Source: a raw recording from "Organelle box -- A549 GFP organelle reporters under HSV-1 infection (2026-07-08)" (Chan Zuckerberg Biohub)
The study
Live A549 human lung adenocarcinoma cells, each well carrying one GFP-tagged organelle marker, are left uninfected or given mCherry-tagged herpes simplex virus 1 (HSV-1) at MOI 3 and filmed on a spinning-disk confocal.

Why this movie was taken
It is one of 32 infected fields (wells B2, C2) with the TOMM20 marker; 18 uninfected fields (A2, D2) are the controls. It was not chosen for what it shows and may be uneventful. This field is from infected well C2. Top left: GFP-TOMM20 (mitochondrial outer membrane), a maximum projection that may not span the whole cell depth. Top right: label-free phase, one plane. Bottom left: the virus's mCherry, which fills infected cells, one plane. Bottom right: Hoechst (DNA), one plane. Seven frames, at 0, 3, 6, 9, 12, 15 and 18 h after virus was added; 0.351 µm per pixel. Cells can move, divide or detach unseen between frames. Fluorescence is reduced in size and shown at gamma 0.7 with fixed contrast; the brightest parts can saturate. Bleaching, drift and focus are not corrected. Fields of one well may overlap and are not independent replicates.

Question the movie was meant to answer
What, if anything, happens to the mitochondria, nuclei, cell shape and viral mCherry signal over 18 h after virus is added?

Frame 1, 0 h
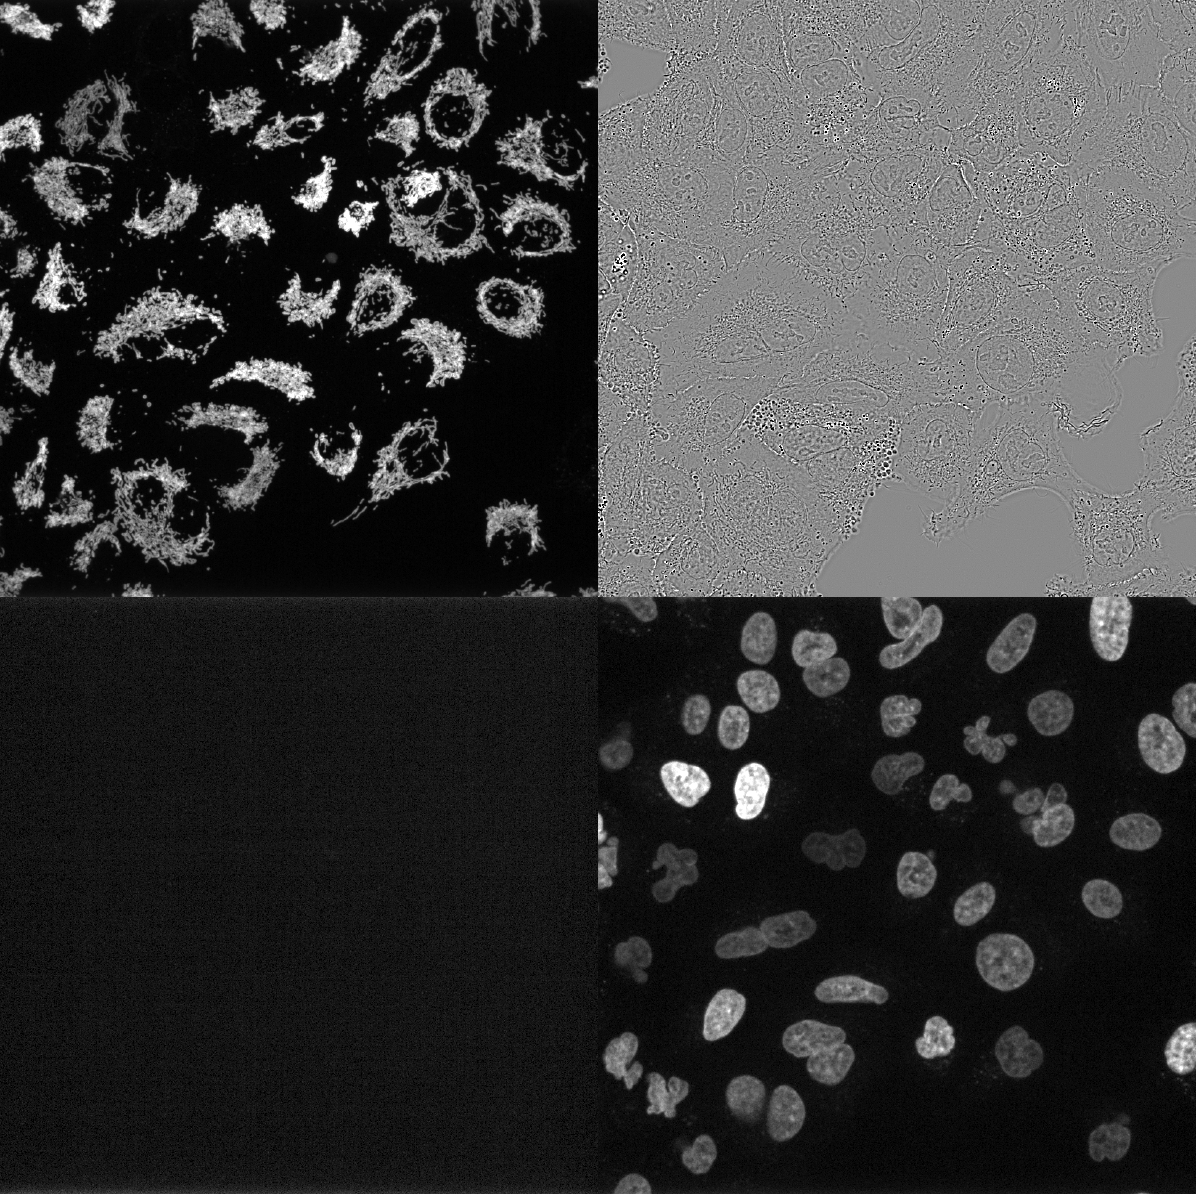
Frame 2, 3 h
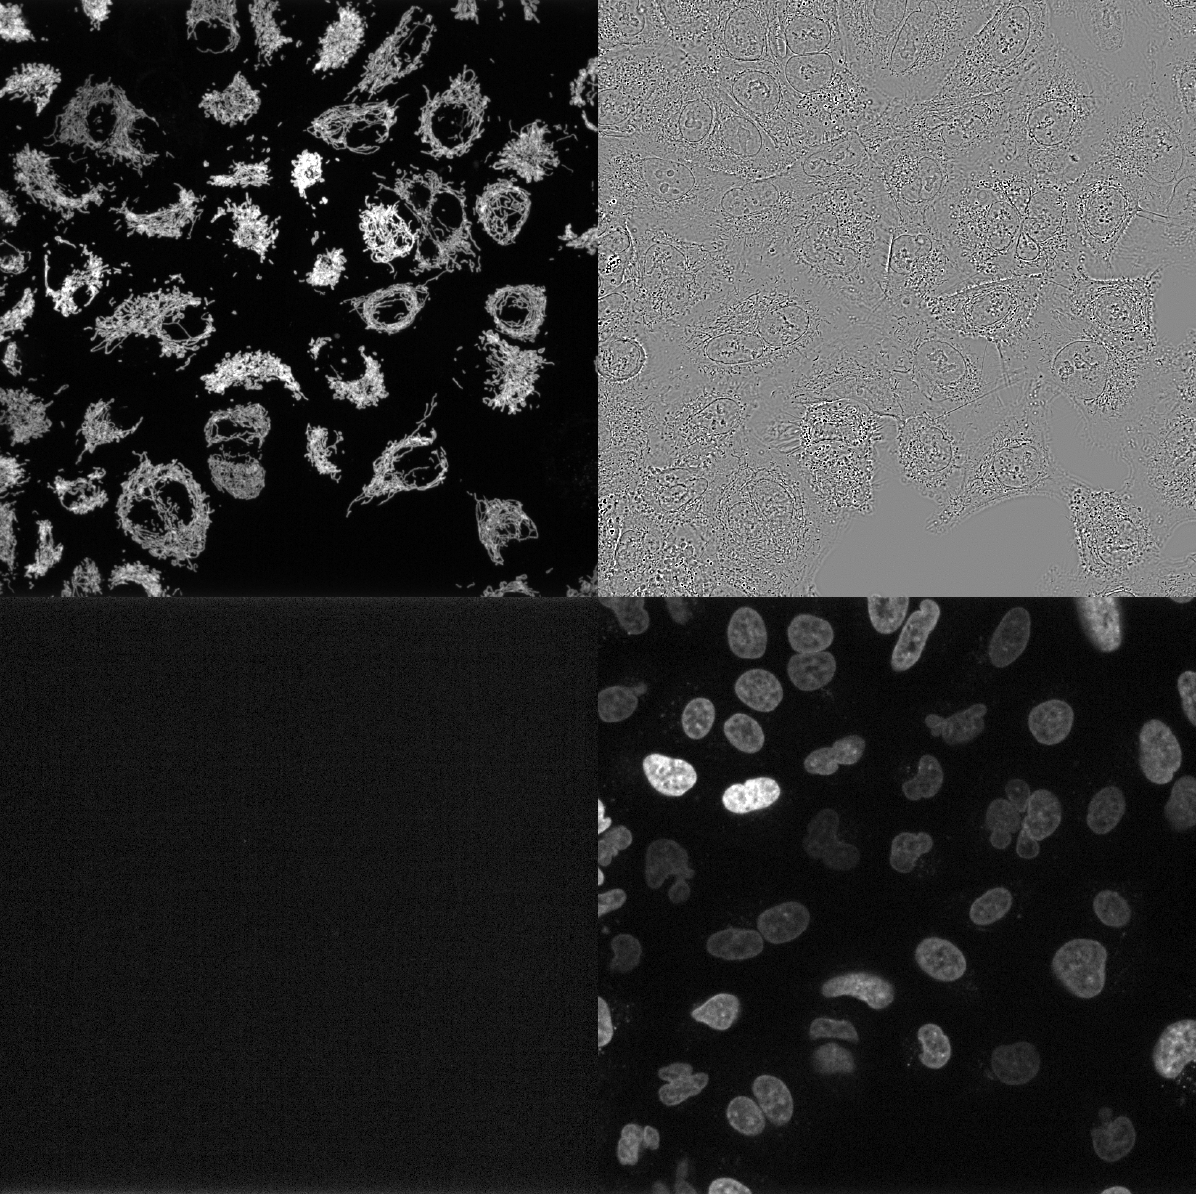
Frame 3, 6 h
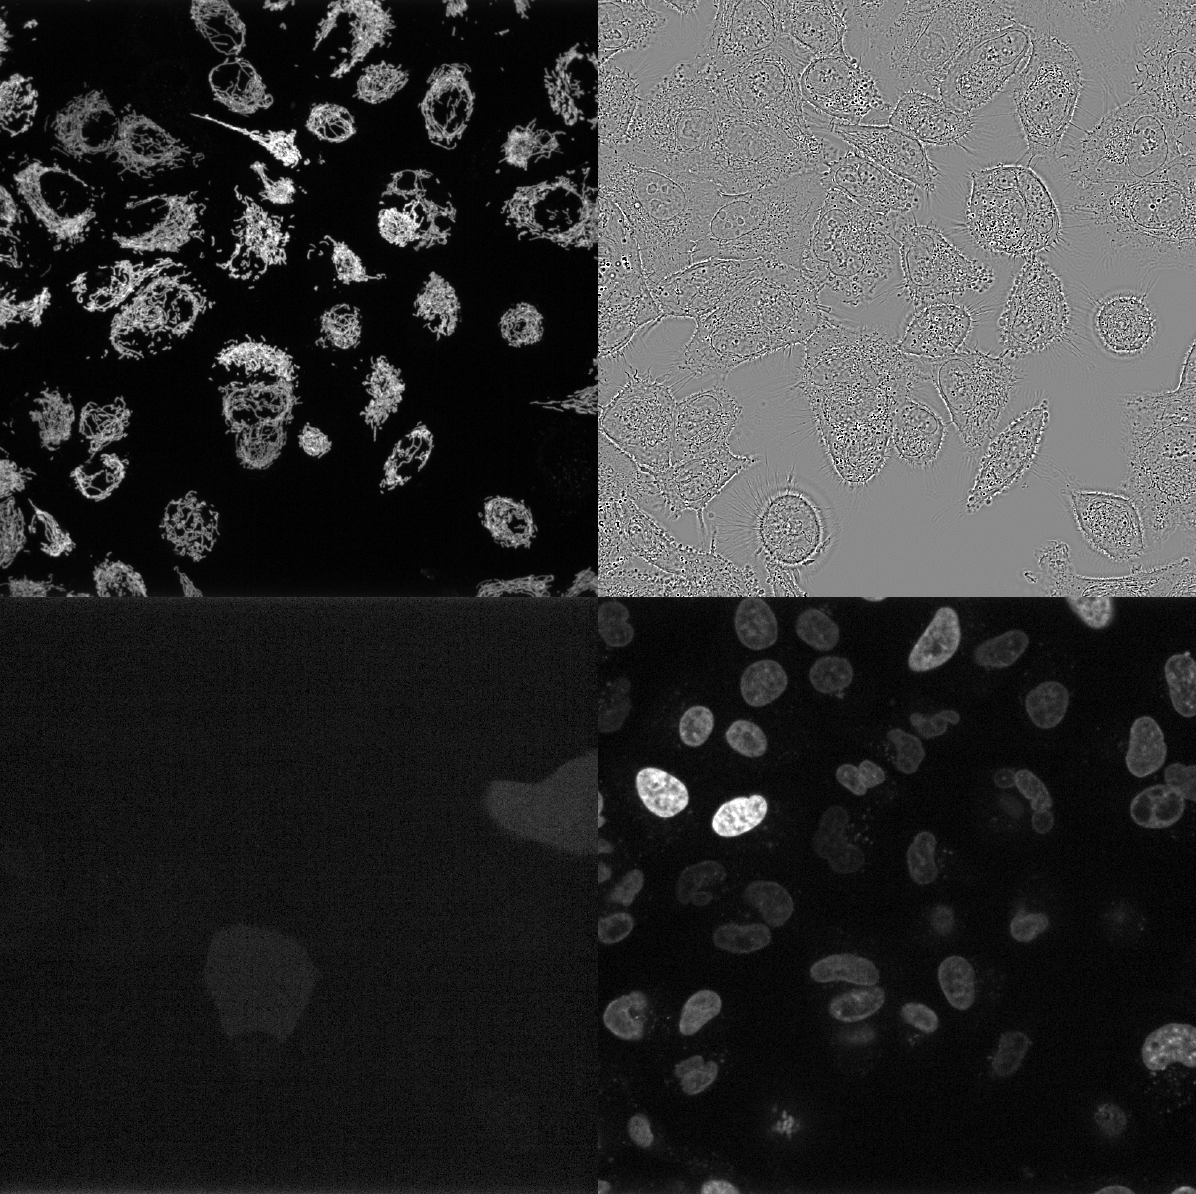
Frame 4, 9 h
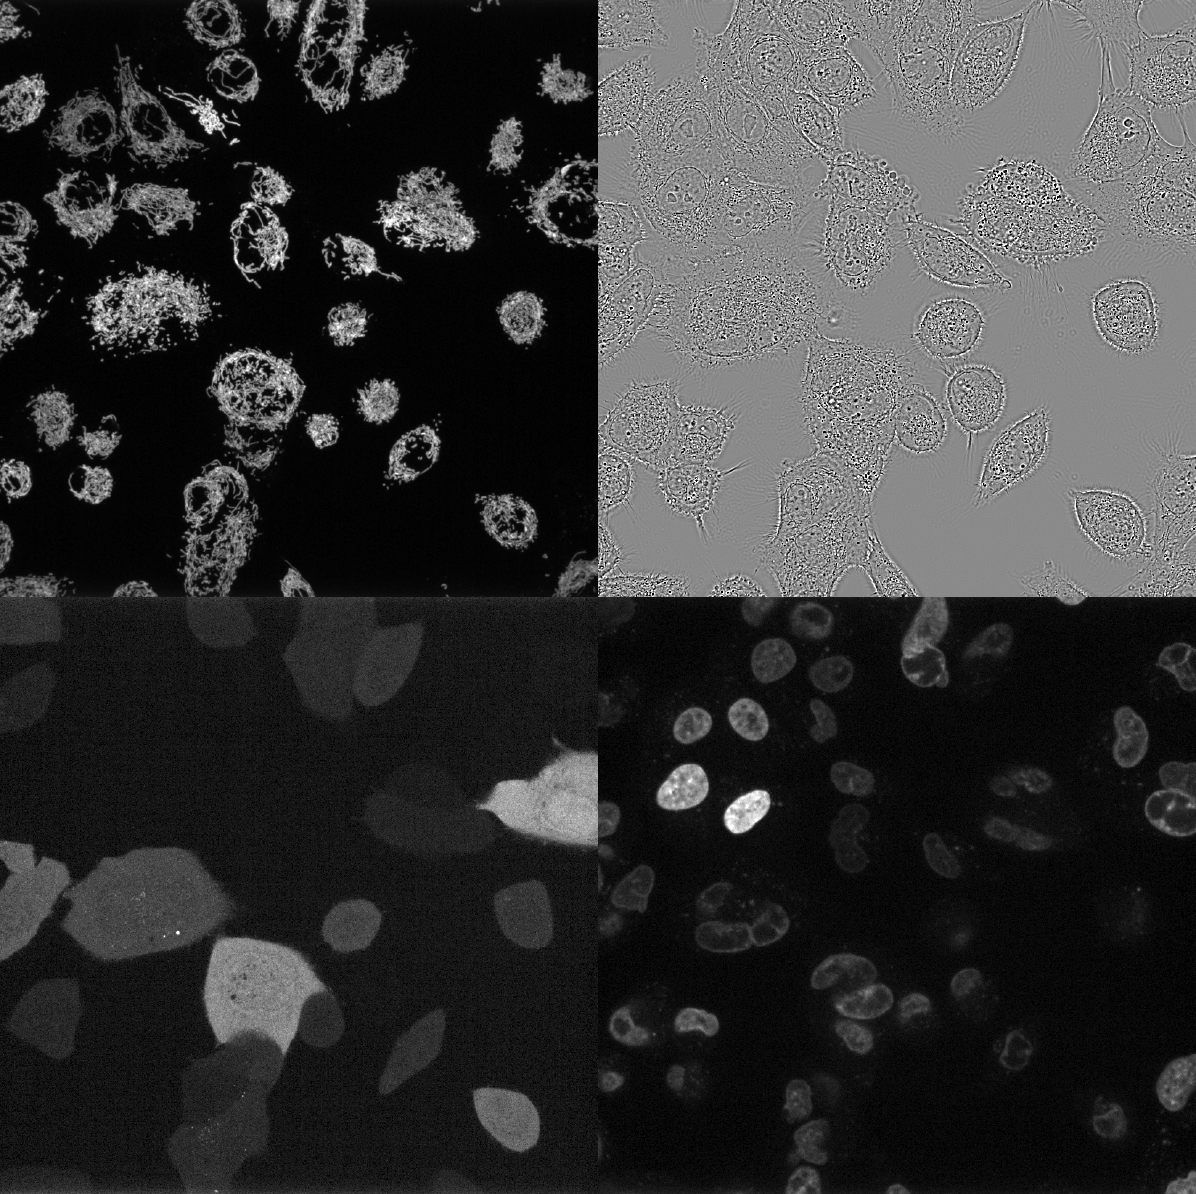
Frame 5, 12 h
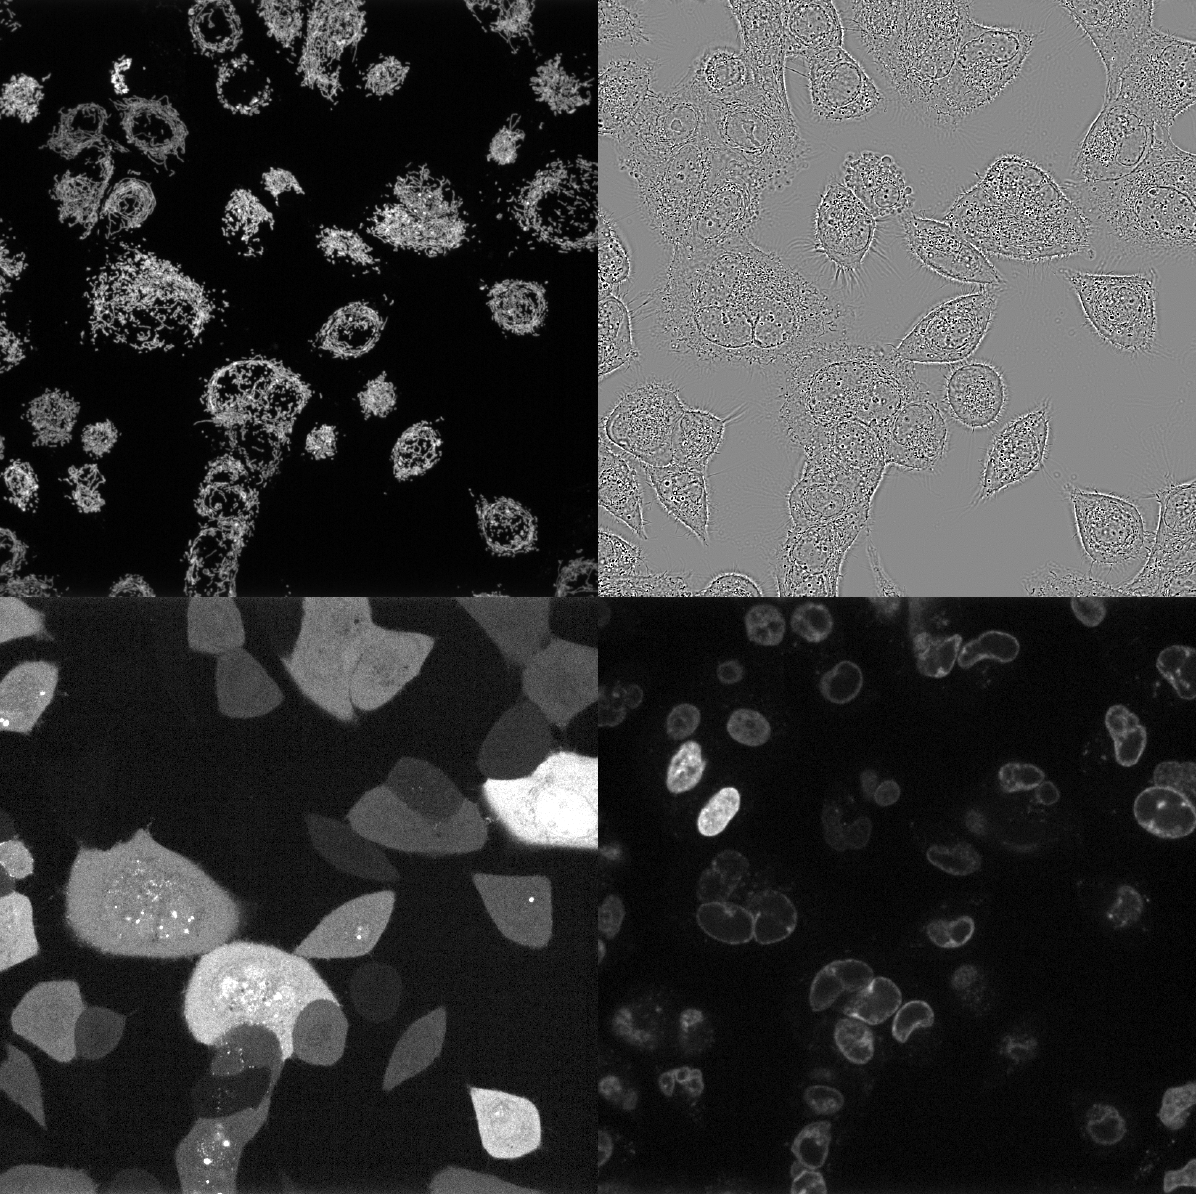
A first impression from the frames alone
Mitochondria elongate before viral expression is detectable, then shorten. Frames: crowded rods at 0 h become longer connected threads at 3 h, while mCherry is at background, and are longest at 6 h, when only about 5 of 43 nuclei are positive. My earlier notes record a similar early rise in two other infected fields but not in three uninfected ones. Established: HSV-1 has been reported to elongate mitochondria in mouse fibroblasts (PMC11045090). Inference: the trigger precedes strong reporter expression and acts on most cells, so entry, tegument proteins, immediate-early genes or a soluble component of the inoculum are candidates, perhaps through reduced DRP1 activity or a stress-induced hyperfusion response. The limits are few wells, three-hour spacing, and cell shape change that could make threads easier to resolve.

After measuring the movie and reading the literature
Mitochondria join up before viral reporter appears
In 3 of 3 filmed fields of lung cells given herpes simplex virus, and 0 of 3 uninfected fields, mitochondria appeared more joined up within three to nine hours in areas where the virus's red reporter was not yet visible, and less joined up where it was; virus-free inoculum was not tested.

What is missing comes first: no virus-free inoculum, no tracked cells and no 3D stacks were available, so neither cause nor mechanism is tested.

In the main field, A549 cells carry crowded short rods at 0 h, more threads at 3 h, loops at 6 h and short pieces at 18 h. I counted free ends per length of skeleton, which rises when threads are cut artificially. It fell early in 3 of 3 infected fields (10.9-11.2 at 0 h to minima of 9.2-9.3) and later rose to 13.2-13.3; 0 of 3 control fields dipped this way. Connected objects in sparse areas lengthened by 10-24% at 3 h in infected fields and shortened by 4-9% in controls.

The timing relative to the reporter is the main addition. No mCherry is visible at 3 h. In reporter-negative sparse tiles, ends fell from 20-21 to 12-14 by 9 h in 3 of 3 infected fields, while controls stayed at 18.6-22.5. At 9 h, reporter-positive tiles had more ends than negative ones in 3 of 3 fields. This compares areas, not one cell over time.

Several results went against the reading. The strictest mask showed no fall in the main movie. Unbranched strand length did not rise at 3 or 6 h. Per-cell regression was unclear at 3 and 6 h and clear only at 9 h. Brightness matching left no net 9 h fall in the main movie, though it did in both B2 fields, and dense areas showed no fall. Late sparse tiles return to, but do not pass, the starting value. "More connected" is therefore safer than "elongated", and the 3 h onset is less secure than the 9 h state.

Maximum projection could contribute, because crossing threads look joined and cells retract by 6 h. It does not easily explain why retracted, reporter-positive areas have more ends. Plate rows differ between groups, the record does not mention mock treatment, and later mCherry at the same position did not track connectivity. Virus, inoculum fluid and visibility all remain possible; I favour early infection at about 0.5. DRP1 and stress hyperfusion are untested.

The nearest paper opened, PMC11045090, reports elongation at 4 and 8 h in mouse fibroblasts; PMC9262197 reports it at early stage in U2OS, and PMC8609356 reports late fragmentation in THP-1. What I did not find in print is the live sequence split by reporter onset. This is a new case of a known kind, in 3 fields of 2 infected wells.

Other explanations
1. Visibility and projection. GFP is a maximum projection, so crossing threads at different heights can look joined, and de-crowding or dimming changes what is traced. For: cells retract by 6 h, ends fall with brightness and width, the per-cell term weakens with density, and main-movie brightness matching leaves no net fall at 9 h. Against: most cells are still spread at 3 h; controls dim similarly at 0-6 h without the change; retracted reporter-positive cells have more ends, not fewer. Sole cause about 0.2; contributor likely.
2. Soluble inoculum component or medium change. For: field-wide, and ends at 6 h do not predict mCherry at 9 h at the same place (rho 0.00, -0.15, -0.01), though cells move. Against: nothing direct; the record does not mention mock treatment. About 0.17.
3. Plate position: infected wells are rows B and C, controls A and D. Against: similar time-0 values (10.3-11.4). About 0.06.
4. Fewer divisions in infected wells. For: nuclei rise only in controls. Against: too few by 3 h (inference). About 0.04.
5. Focus or bleaching. Against: main-movie sharpness 0.133 to 0.134 from 0 to 3 h, saturation under 0.4%; the added-blur test kept the pattern. About 0.03.

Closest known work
Nearest: PMC11045090 (passages opened). HSV-1 in mouse fibroblasts: elongated mitochondria by cryo-SXT at 4 hpi, more at 8; SBF-SEM length 2.0 µm to 2.8 at 8 h and 2.9 at 12 h. Same: early elongation and thinning. Differs: fixed mouse cells, no reporter split, no later shortening in the passages read.
PMC9262197 (opened): U2OS; long mitochondria in more tomograms at early (ICP0 positive, gC negative) and late stages. So elongation before late-gene expression is already in print. Differs: fixed at 9 hpi; persists late.
PMC7948757 (opened): TOM20 in HFF, individual organelles at stage 1, networks at stage 4; fixed.
PMC8609356 (opened): THP-1 fragmentation at 18 h; cites UL12.5-linked hyperfusion in mouse.
PMC13585023 preprint (opened): inhibited fusion, smaller network; fits late phase, opposite to early.
PMC7920353 (abstract only): influenza elongation through DRP1.
Left as new: the live A549 time course with opposite states in reporter-negative and reporter-positive areas of one field.

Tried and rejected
Sato-ridge end count: large infected-only fall, but it did not respond to artificial cuts (12.3 to 12.5) in the version tested, so given no weight. Strand length between branch points: no consistent effect. Per-cell watershed index: right direction, not clear at 3 or 6 h. Position-matched 6 h ends v 9 h mCherry: none. Cell tracking not attempted at 3 h spacing.

